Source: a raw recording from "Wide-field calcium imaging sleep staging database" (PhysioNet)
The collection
Widefield GCaMP recordings of 12 mice at 16.81 Hz, divided into 10 s epochs that the authors scored as wake, NREM sleep, REM sleep or artefact. The title indicates that it was assembled for sleep staging.

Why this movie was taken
It is one minute from one of many recordings, of mouse Ms3. The minute was picked to include a change of state if there was one, not for what the images show. The authors' scores are REM sleep for 0-30 s and awake for 30-60 s; no stimulus is mentioned. The single panel shows the whole dorsal cortex, with the front apparently up. Grey level reports the processed GCaMP calcium signal: mid-grey is baseline, white +3.1%, black -3.1%; outside the brain is also black. One contrast is used throughout. The 504 frames cover 0-60 s, each the mean of 2 (about 0.12 s per frame). Images are enlarged 4-fold; scale and exact genotype are not given. Single cells are not resolved. The whole-brain mean appears to have been removed, so shared slow waves are hidden and regions can look opposed.
Question the movie can be used to ask: how, if at all, does the spatial pattern or timing of cortical calcium signals differ between the scored states?

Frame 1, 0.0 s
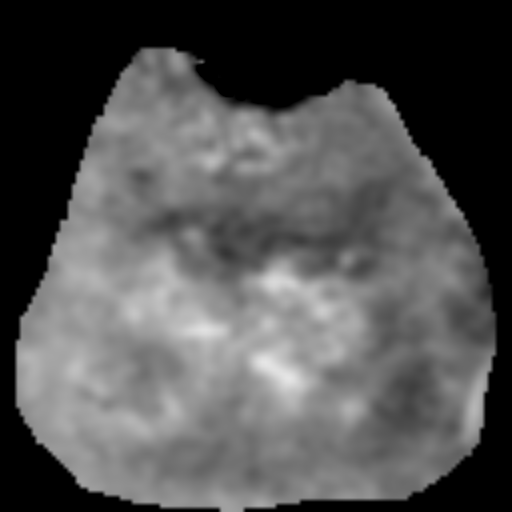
The dorsal cortex of a mouse is shown from above: frontal and motor areas at the front, somatosensory areas further back and to the sides, retrosplenial cortex along the posterior midline and visual cortex flanking it. When its neurons fire, calcium enters and GCaMP brightens, so each patch pools the activity of many cells and their processes, lagging the spikes somewhat. Thalamic input, links across the callosum and brainstem and forebrain neuromodulators set which areas are active together. In REM sleep, from other work, acetylcholine is high while noradrenaline and serotonin neurons are nearly silent, and the cortex is activated from within while muscles lose tone. Waking restores the monoamines, sensory engagement and movement. The minute spans a scored passage from REM to wake and can test whether regional patterns change with it.

The mouse is scored as in REM. Medial posterior cortex, probably retrosplenial and adjoining parietal areas, stands above the brain mean in several patches, while a band crossing both hemispheres just in front, probably motor and medial somatosensory cortex, lies below it. One hemisphere's posterolateral cortex is also low, without a clear match opposite. Retrosplenial activation is reported in REM elsewhere, but one frame cannot establish it here, and with the mean removed, low means only relatively less active.

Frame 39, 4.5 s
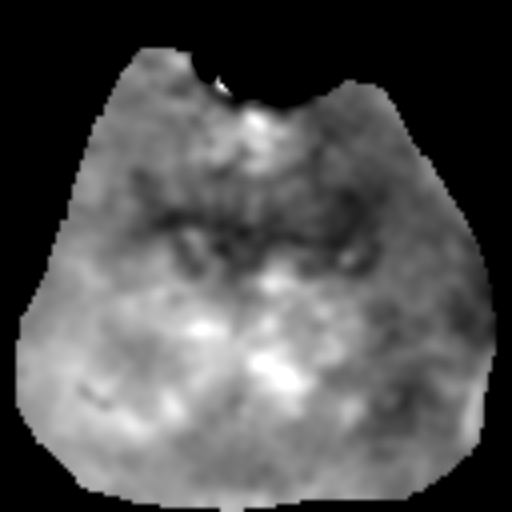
The cortex keeps the same regional arrangement within scored REM, but its strength waxes rather than travelling as a wave. The contrast between regions is weak and almost steady until about 1.7 s. From about 2 s to 4.5 s, medial posterior cortex, probably retrosplenial, climbs from roughly 1.4% to 2.2% above the mean while the motor-somatosensory band sinks from about 0.7% to 1.2% below it. These populations probably share a slowly varying drive, perhaps cholinergic or thalamic, that favours posterior midline areas. Because the mean is removed, a posterior rise alone could make the band look more suppressed.

Posterolateral cortex of one hemisphere also rises. Its counterpart eases only briefly near 3 s and is low again by 4.5 s, while the frontal and lateral cortex of that hemisphere sinks too, so the swing is not fully bilateral. Frontal midline cortex brightens briefly near 1.6 s, fades, then returns larger at 3.8-4.5 s; its flickering border means slight brain movement could contribute. The fine details stay fixed as they strengthen, so uncorrected blood-volume changes in vessels may also add to this seconds-long swing.

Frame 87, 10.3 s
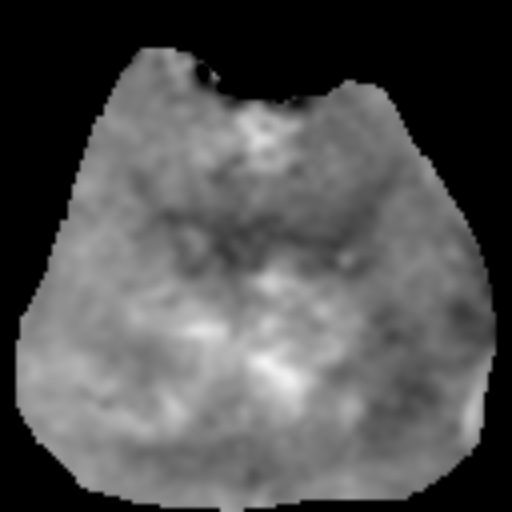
The posterior-favouring episode reaches a plateau and then subsides while the mouse is still scored as REM. Medial posterior cortex stays high and the motor-somatosensory band low until about 7.4 s. Both then move toward the brain mean by 9.3 s and remain weaker at 10.3 s. They relax together in place, which fits a common drive fading better than activity spreading between them, though mean removal ties their signs together and blood volume could follow the same course. The high posterolateral cortex falls back more than the probable retrosplenial patches, so the midline areas keep the most persistent relative activity. The opposite posterolateral cortex stays low.

Frontal midline cortex follows a different rhythm: it peaks near 5.5 s, dips at 6.4 s, recovers by 7.4-8.3 s, then becomes weaker and more diffuse. Its narrow midline shape at the peak makes a sinus or movement contribution more likely than I suggested earlier.

Swings this large within REM mean that contrast alone cannot mark waking.

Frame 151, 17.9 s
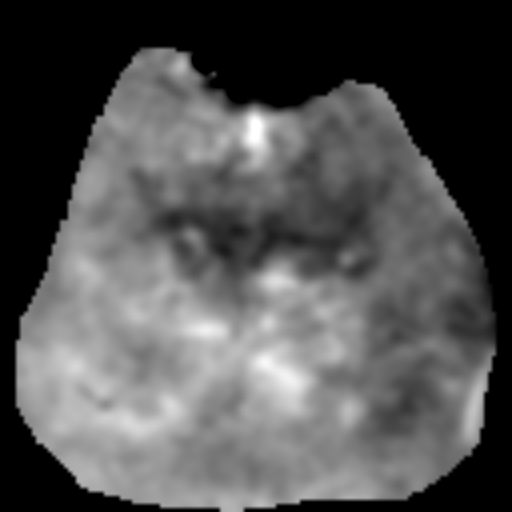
Still in scored REM, the cortex enters a second posterior-favouring episode, so this arrangement recurs within the state. The probable retrosplenial patches strengthen and the motor-somatosensory band sinks together from about 11 s, and both hold a plateau from about 13-14 s. Their shared start fits a common slow influence, such as cholinergic or thalamic input, although mean removal also ties their signs. The ending is less uniform: after 16 s the retrosplenial patches ease, mainly in one hemisphere, while the band stays at its low level to 17.9 s and posterolateral cortex of the high hemisphere remains raised. Regional inputs of their own could add this difference. Slow blood-volume changes remain an alternative.

The opposite posterolateral cortex stays low, so the hemispheric imbalance persists; unequal optical or vascular conditions could explain it as readily as unequal firing.

The frontal midline signal is strong at 14.1 s, faint at 15.4-16.6 s and strongest, as a narrow streak, at 17.9 s. It is out of step with the posterior areas, and sinus or movement effects remain likely.

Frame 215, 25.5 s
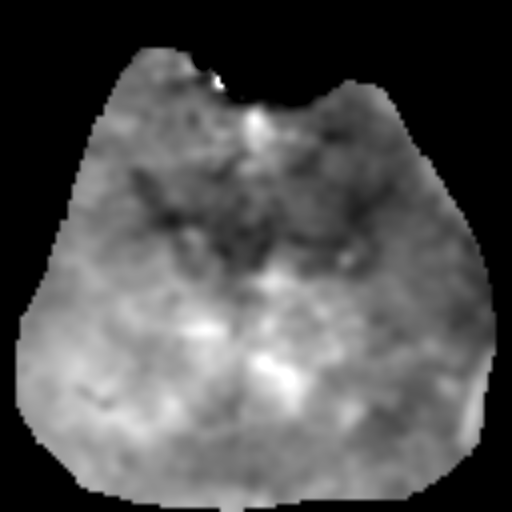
Still scored as REM, the cortex relaxes and then begins a third posterior-favouring episode, again without rearranging its posterior map. The motor-somatosensory band moves toward the brain mean between 19.2 and 23.0 s, then sinks again by 24.2 s. The probable retrosplenial patches never lose their lead and brighten again to 25.5 s. Three episodes roughly 10 s apart could reflect slow fluctuations in neuromodulatory or thalamic drive, but vasomotion, the slow rhythm of arterial diameter, has power near 0.1 Hz that is higher in REM than in quiet waking [PMC7758068] and could produce them through blood volume.

As in the first episode, the relative low spreads forward into frontal motor cortex, mostly in the hemisphere whose posterolateral cortex has been low. The difference this time lies further back: that posterolateral area eases from about 0.9% to 0.5% below the mean, and the lateral cortex beside it does not deepen as it did near 5 s. The imbalance therefore changes between episodes, so a fixed optical difference cannot explain all of it.

The frontal midline signal fades by 23.0 s and returns with the band's swing, so its earlier independence is not constant; movement or sinus effects remain possible.

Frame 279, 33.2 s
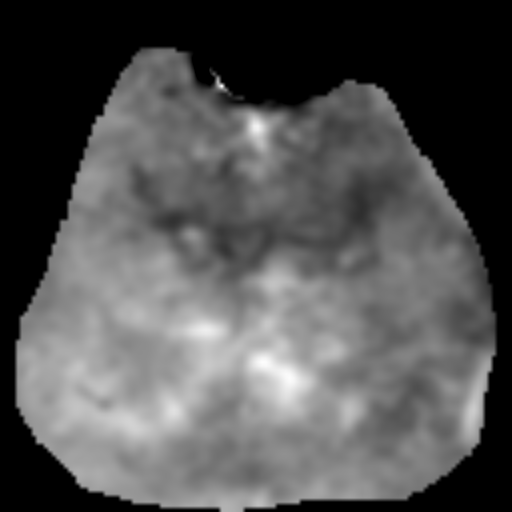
The cortex passes the scored REM-to-wake boundary at 30 s without an abrupt change in its regional map. The third posterior-favouring episode is strong from 25.5 to about 28 s, then fades gradually. The motor-somatosensory band moves unevenly toward the brain mean by 33.2 s, while the probable retrosplenial patches ease slightly but keep their lead. Lateral, probably somatosensory, cortex of the lower hemisphere also approaches the mean, softening the imbalance, although a lateral frontal patch there stays low.

Waking can recruit motor and sensory areas in other work, but this fading began before 30 s and resembles earlier relaxations within REM, so it is not yet a waking signature. A shared arousal response would be hidden by mean removal, and 10 s scoring does not fix the moment of awakening.

The frontal midline signal weakens by 30.7 s and partly returns afterwards, as it did within REM; movement or sinus effects remain possible.

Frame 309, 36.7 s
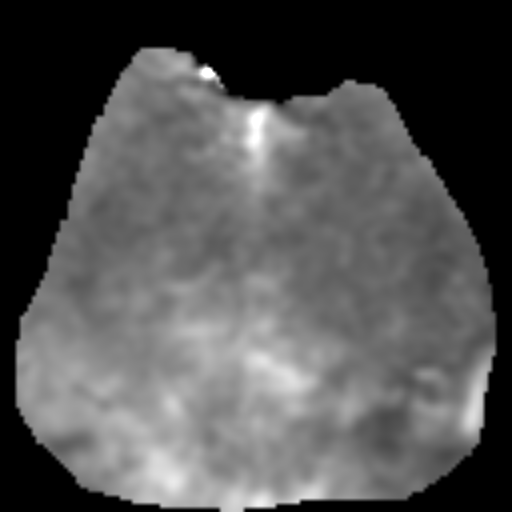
The mouse probably starts to move at about 34.6 s, and the cortex then loses most of the regional contrast it carried through REM. Until this moment the brain's edges had stayed almost still. From 34.6 s one hemisphere's lateral margin brightens, and by 34.8 s a sharp low strip lies along the opposite hemisphere's posterior margin. It lasts to 36.5 s, then vanishes within about 0.2 s as the posterior margin rises. Such linked edge changes suggest a held shift of the brain under the skull, with behavioural awakening nearer 34.6 s than the scored 30 s.

The motor-somatosensory band is still low at 34.4-34.6 s, about 1.1% below the mean, then rises to about 0.5% below by 36.1-36.7 s. The probable retrosplenial patches dim but keep some lead, while lateral posterior cortex of the previously high hemisphere moves toward the mean. Arousal, through returning noradrenaline and thalamic drive, probably engages motor and sensory areas again. This flattening is more complete than the relaxations within REM. However, cortical arterioles dilated in REM constrict within a few seconds of waking [PMC7758068], so falling blood volume could also erase the pattern.

The frontal midline streak strengthens from 35 s with the other edge signals, so it fits movement more than frontal firing.

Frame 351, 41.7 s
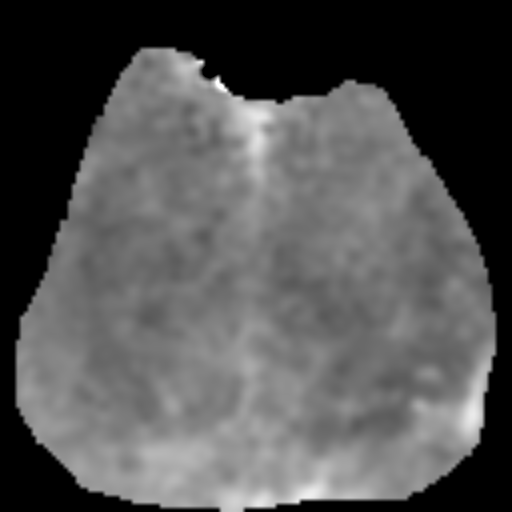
The cortex stays in the flattened pattern it entered after the scored awakening, and the probable retrosplenial patches now lose the lead they held throughout REM. They fade to about 0.7% above the mean by 38-39 s, hold there to about 41 s, then nearly merge with neighbouring cortex at 41.7 s. The loss therefore comes in two steps rather than one. The motor-somatosensory band continues toward the mean, and no full posterior-favouring episode rebuilds, although the REM spacing of about 10 s would allow one. This persistence strengthens the case for a state-related change: waking drive probably spreads activity more evenly among regions. The first step matches the few seconds in which arterioles constrict after REM [PMC7758068]; the later step is slower than that, but continuing blood-volume change is not excluded.

One hemisphere's posterolateral cortex is low again at 40.1-41.7 s, so some imbalance survives.

The mouse probably moves again at 40.2-40.7 s: the lateral margin brightens abruptly while the opposite posterior margin goes low, the same pairing as at 34.8 s. Striped distortion replaces the frontal midline streak at 39.2 s, also suggesting displacement. The thin line along the midline at 41.7 s probably follows the sagittal sinus, so it points to vascular or movement effects more than firing.

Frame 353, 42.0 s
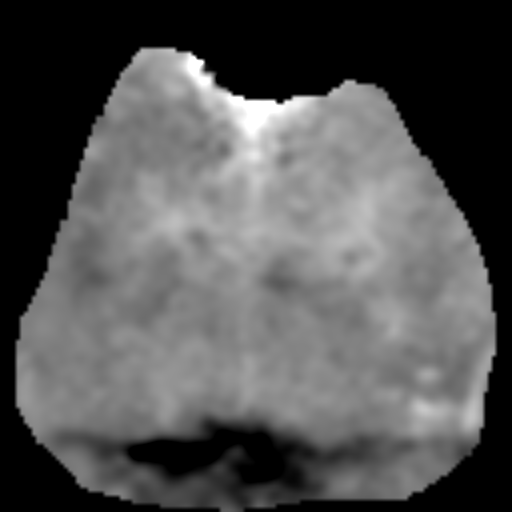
The awake mouse probably makes an abrupt movement that shifts its brain beneath the skull. Within about 0.12 s, a deep low band replaces the raised posterior margin, crossing the midline into both hemispheres. Its course fits the transverse sinuses and their confluence, where a small slide of dark vessel against brighter tissue would change the signal sharply. Neurons falling silent is unlikely: calcium and GCaMP usually decay more gradually, and the band ignores functional borders. The frontal midline brightens strongly one step earlier, at 41.9 s, and opposite changes at the two ends fit a front-to-back shift. A sudden change in venous filling could contribute.

Motor and somatosensory cortex, low during REM, now rises by about 0.7-0.9% in both hemispheres, and the low posterolateral cortex nears the mean. The deep posterior low pulls the brain mean down, so mean removal would lift all other cortex, but only by about 0.5%, and medial posterior cortex does not rise at all. Displacement of uneven tissue brightness, or movement-related firing, must therefore add to the pattern. A single frame cannot separate these, so this rise is not secure evidence of a waking pattern.

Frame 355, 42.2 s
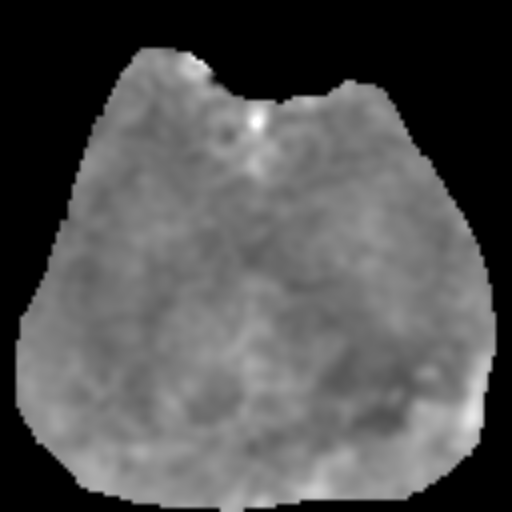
The brain probably springs back after the awake mouse's brief movement. The low band along the probable transverse sinuses has mostly gone within about 0.12 s and is absent by 42.2 s, when the posterior margin is again slightly raised. The frontal midline signal shrinks over the same two steps to a small spot. Such a quick reversal at both ends fits tissue sliding back under the skull. It makes a change in venous filling less likely, and is hard to explain by neurons stopping and resuming firing.

The motor and somatosensory patches lose most of their rise in the first 0.12 s and are back near the brain mean by 42.2 s. That is faster than pooled GCaMP signals usually decay after a burst of firing, so displacement together with mean removal probably produced the rise at 42.0 s, not movement-related activity.

Posterolateral cortex beside the bright lateral margin becomes low again, but its sharp edges leave residual displacement possible. Medial posterior cortex keeps only faint patches above the mean, so the flattened waking pattern returns without a REM-like episode.

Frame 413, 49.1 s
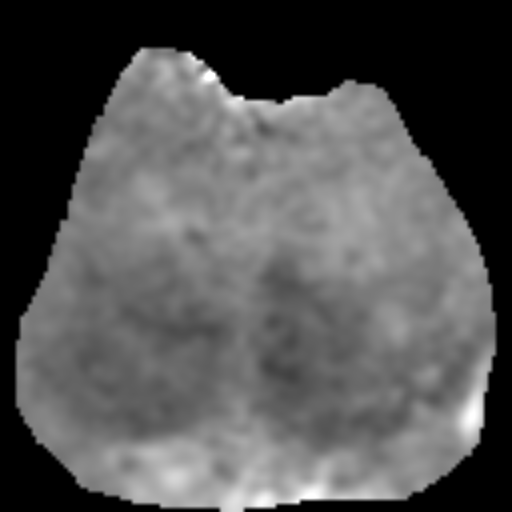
The awake cortex develops nearly the reverse of its REM map. The change is a gradual slide: from about 44 s both hemispheres' posterior areas, probably retrosplenial, parietal and medial visual cortex, pass below their baseline and sink to about 0.5-0.9% below by 49.1 s. Frontal motor and anterior somatosensory areas rise modestly above, with paired patches visible at 44.5 s and more lift in one hemisphere. Waking drive probably now favours motor and somatosensory populations over posterior midline ones; motor cortex is the most active area in waking in other mice [PMC9653484]. The flattening after 36 s therefore looks like a transition. However, if each site's baseline is its own average over the recording, losing a REM pattern contained in that average would leave its negative without a true reversal.

Dark, branch-like lines within the low suggest vessels, so a delayed change in blood volume could contribute. The midline strip stays nearer the mean, probably because the sagittal sinus covers cortex there.

Before the slide, the mouse probably moves again: at 42.5-43.3 s one hemisphere's posterior margin is sharply low, and at 44.3-44.5 s the posterior and lateral margins flare. The map change outlasts these events and does not follow their steps. The raised posterior margin probably lies over sinuses or midbrain, so it is weak evidence of cortical firing.

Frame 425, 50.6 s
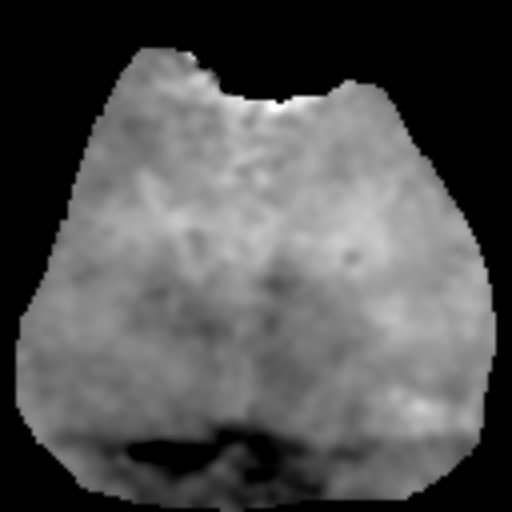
The awake mouse probably moves repeatedly, shifting its brain under the skull as at 42.0 s. The first shift comes at 49.3 s: a low band crosses the whole posterior margin along the probable transverse sinuses for a single step while the frontal edge brightens. A one-sided low in the posterior margin follows at 49.5-49.9 s. At 50.5-50.6 s the full-width band returns deeper, again with frontal brightening, so these look like a short series of jolts rather than one event.

The reversed waking map holds between them: medial posterior cortex stays low, easing around 49.4-49.9 s with the disturbed margin and deepening again from 50.0 s to 50.3 s, with motor and anterior somatosensory areas modestly higher. Anterior cortex jumps at 49.3 and 50.6 s, in step with the full-width lows. At 49.3 s the jump has gone one step later, too fast for ordinary GCaMP decay, so displacement and mean removal probably produce most of both jumps. Probable retrosplenial areas do not share the jump at 50.6 s, and they were already lower than anterior cortex before it, so that contrast is not a by-product of this movement. It could still reflect either reduced relative firing or blood volume.

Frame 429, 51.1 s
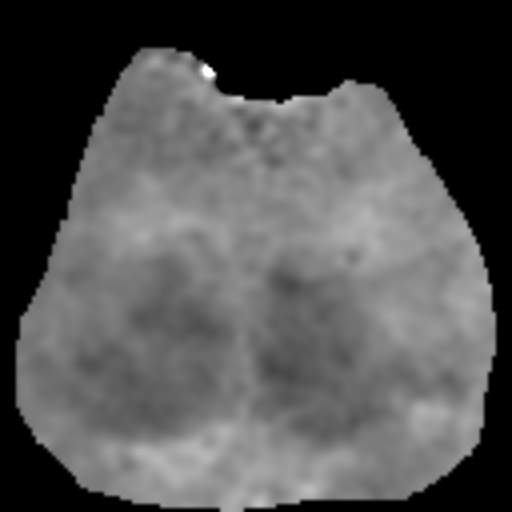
The awake cortex keeps its reversed map through the movement, so this map looks like a sustained state lasting several seconds rather than a product of the jolt. Within about 0.12 s, by 50.7 s, the low band along the probable transverse sinuses vanishes and the posterior margin briefly overshoots. This is again what tissue springing back under the skull would produce. A small bright spot at one frontal edge sharpens by 51.1 s, so slight displacement or movement may continue.

Probable retrosplenial, parietal and medial visual cortex are low in both hemispheres at 50.7 s and stay so, about 0.5-0.9% below the mean. Motor and anterior somatosensory areas lose their extra rise in that single step, which is too quick for ordinary GCaMP decay, so displacement and mean removal probably made most of it. The retrosplenial areas had not shared the rise, so mean removal alone is not enough. Anterior cortex then gains only about 0.1-0.2% over the next 0.4 s, too little to show a clear regional firing response to the movement, although a brain-wide one would be hidden. The steady posterior low still fits either reduced relative firing or a slower blood-volume change.

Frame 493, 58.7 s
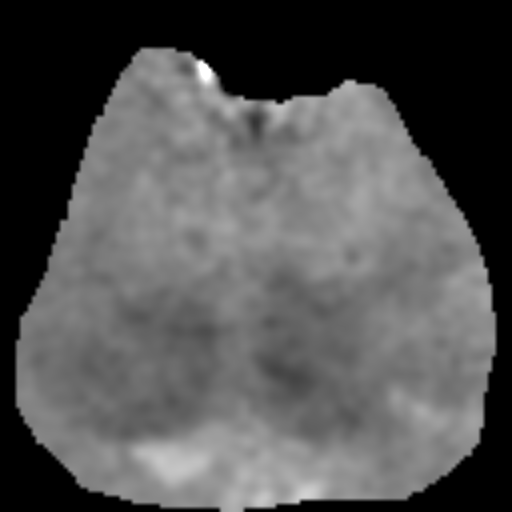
The awake mouse probably keeps moving until about 54.4 s, yet its cortex holds the reversed map almost to the end of the minute. One hemisphere's posterior margin is deeply low at 51.4-52.2 s; at 53.3 s a full-width low along the probable transverse sinuses, the deepest of the minute, appears for one step with frontal brightening; and a low strip returns at 53.7-54.3 s. These repeat the earlier shifts of the brain under the skull.

Posterior midline areas stay relatively low for more than 10 s after leading throughout REM. Probable retrosplenial, parietal and medial visual cortex ease at about 54-55 s, then deepen again from 56 s without regaining the lead.

Paired patches in motor and anterior somatosensory cortex strengthen at 51.4-52.1 s and 53.3-53.9 s, almost exactly while the posterior margin is displaced, and fade by 54.5 s when it settles. Movement-related input to limb and motor areas could produce them, but so could displacement and mean removal, so they are not independent evidence of firing. A modest anterior rise then rebuilds from about 56 s, when the edges are mostly quiet, and fits sustained waking drive better.

The regional pattern thus differs between these scored states, but one transition cannot separate neuronal reorganisation from a lasting blood-volume change.

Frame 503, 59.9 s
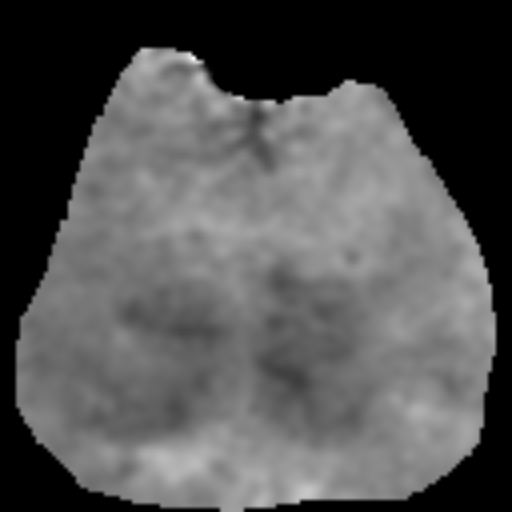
The awake cortex ends the minute with its reversed map intact. Probable retrosplenial, parietal and medial visual cortex stay low in both hemispheres, while motor and anterior somatosensory cortex stays modestly higher. A faint raised strip just in front of the posterior low is clearer from 59.3 s, roughly where the motor-somatosensory band was low in REM. This fits continued waking drive to those areas, but the gain is small.

By 59.9 s the posterior low is less even, and oblique lines within it stand out at fixed places in each hemisphere. They probably follow veins or arteries, which strengthens the case that blood volume contributes to the low, though reduced relative firing may underlie its broad extent.

The frontal midline signal changes shape from step to step and ends as a branching low line, probably the anterior sagittal sinus and its tributaries. Such rapid changes suggest small brain movements or venous effects, not frontal firing.

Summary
Thalamic input, callosal links and neuromodulators set which cortical areas are active together, and GCaMP reports each area's pooled calcium relative to the brain mean. During scored REM (0-30 s), medial posterior cortex, probably retrosplenial and parietal, stayed above the mean while a motor-somatosensory band stayed below it. This contrast waxed and waned in place, peaking near 4.5-7 s, 12-18 s and 25-28 s, perhaps through slow cholinergic or thalamic drive, or blood volume. The map crossed the scored awakening at 30 s without a jump. At 34.6 s the brain's edges were first clearly displaced, probably by the waking mouse moving, and the map then fell to about a third of its REM strength by 38.6 s. After a pause it passed through zero near 44 s and reversed: posterior areas sank in both hemispheres and motor and anterior somatosensory areas stood modestly higher, lasting to 59.9 s with some easing near 54-55 s. Returning monoamines and sensory or motor engagement could produce this shift. The brain probably slid briefly under the skull at 42.0, 49.3, 50.6 and 53.3 s, darkening the probable transverse sinuses, with longer one-sided shifts between 34.7 and 54.4 s.

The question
The movie answers it partly. The regional pattern clearly differs: posterior midline cortex leads at 0.0 and 25.5 s (REM), contrast is nearly lost at 41.7 s, and the order is reversed at 59.9 s (wake). The reversal lags the score by about 14 s but the first clear movement by only about 9 s, so part of the lag may be late awakening within the 10 s scoring. Timing differs less clearly: REM showed roughly 10 s swings in strength, and wake a slower drift with movement jolts. Another recording of this mouse (Ms3_fc11) has nearly the same REM map and also flattens toward waking, but its reversal is weak and gone by about 54 s, so the flattening repeats and the lasting reversal does not. A REM-to-wake recording of a second mouse (Ms7_fc4) lacks this REM map. Strong retrosplenial activity in REM and motor activity in wake are reported elsewhere [PMC9653484], yet blood volume or movement may contribute here. Fast or brain-wide rhythms are not assessable, and NREM is not sampled in this minute.

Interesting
1. The late wake map mirrors the REM map even in detail: streaks beside the posterior midline that are bright at 25.5 s are dark at 59.9 s (whole-map correlation about -0.8). These areas may share one axis of activity, but vessel-like shapes suggest blood signals or imperfect correction for them. A baseline taken as each site's own average could also make one state the negative of another: an all-awake recording of this mouse (Ms3_fc12) shows opposed early and late maps too. I am confident of the match, not its cause. Test with a fixed baseline, simultaneous haemoglobin imaging, calcium-insensitive GFP and electrodes.

2. The map is lost in two steps, at about 35-38.6 s and 41-44 s, starting with the first clear movement rather than the scored boundary. Arterioles constrict within a few seconds of waking from REM [PMC7758068], which suits the first step; the slower reversal may be cortical reorganisation as neuromodulators return, or slower vessels. Confidence is moderate to low. Align many awakenings to EMG and pupil, and record noradrenaline and acetylcholine sensors.

3. Posterolateral cortex was lower in one hemisphere during REM, on the same side in Ms3_fc11, which favours a fixed anatomical, vascular or optical cause. It eased in the third episode but not the first, so a fixed cause cannot explain all of it; unequal REM drive is possible. Confidence is low. Test across mice with bilateral electrodes and haemoglobin imaging.

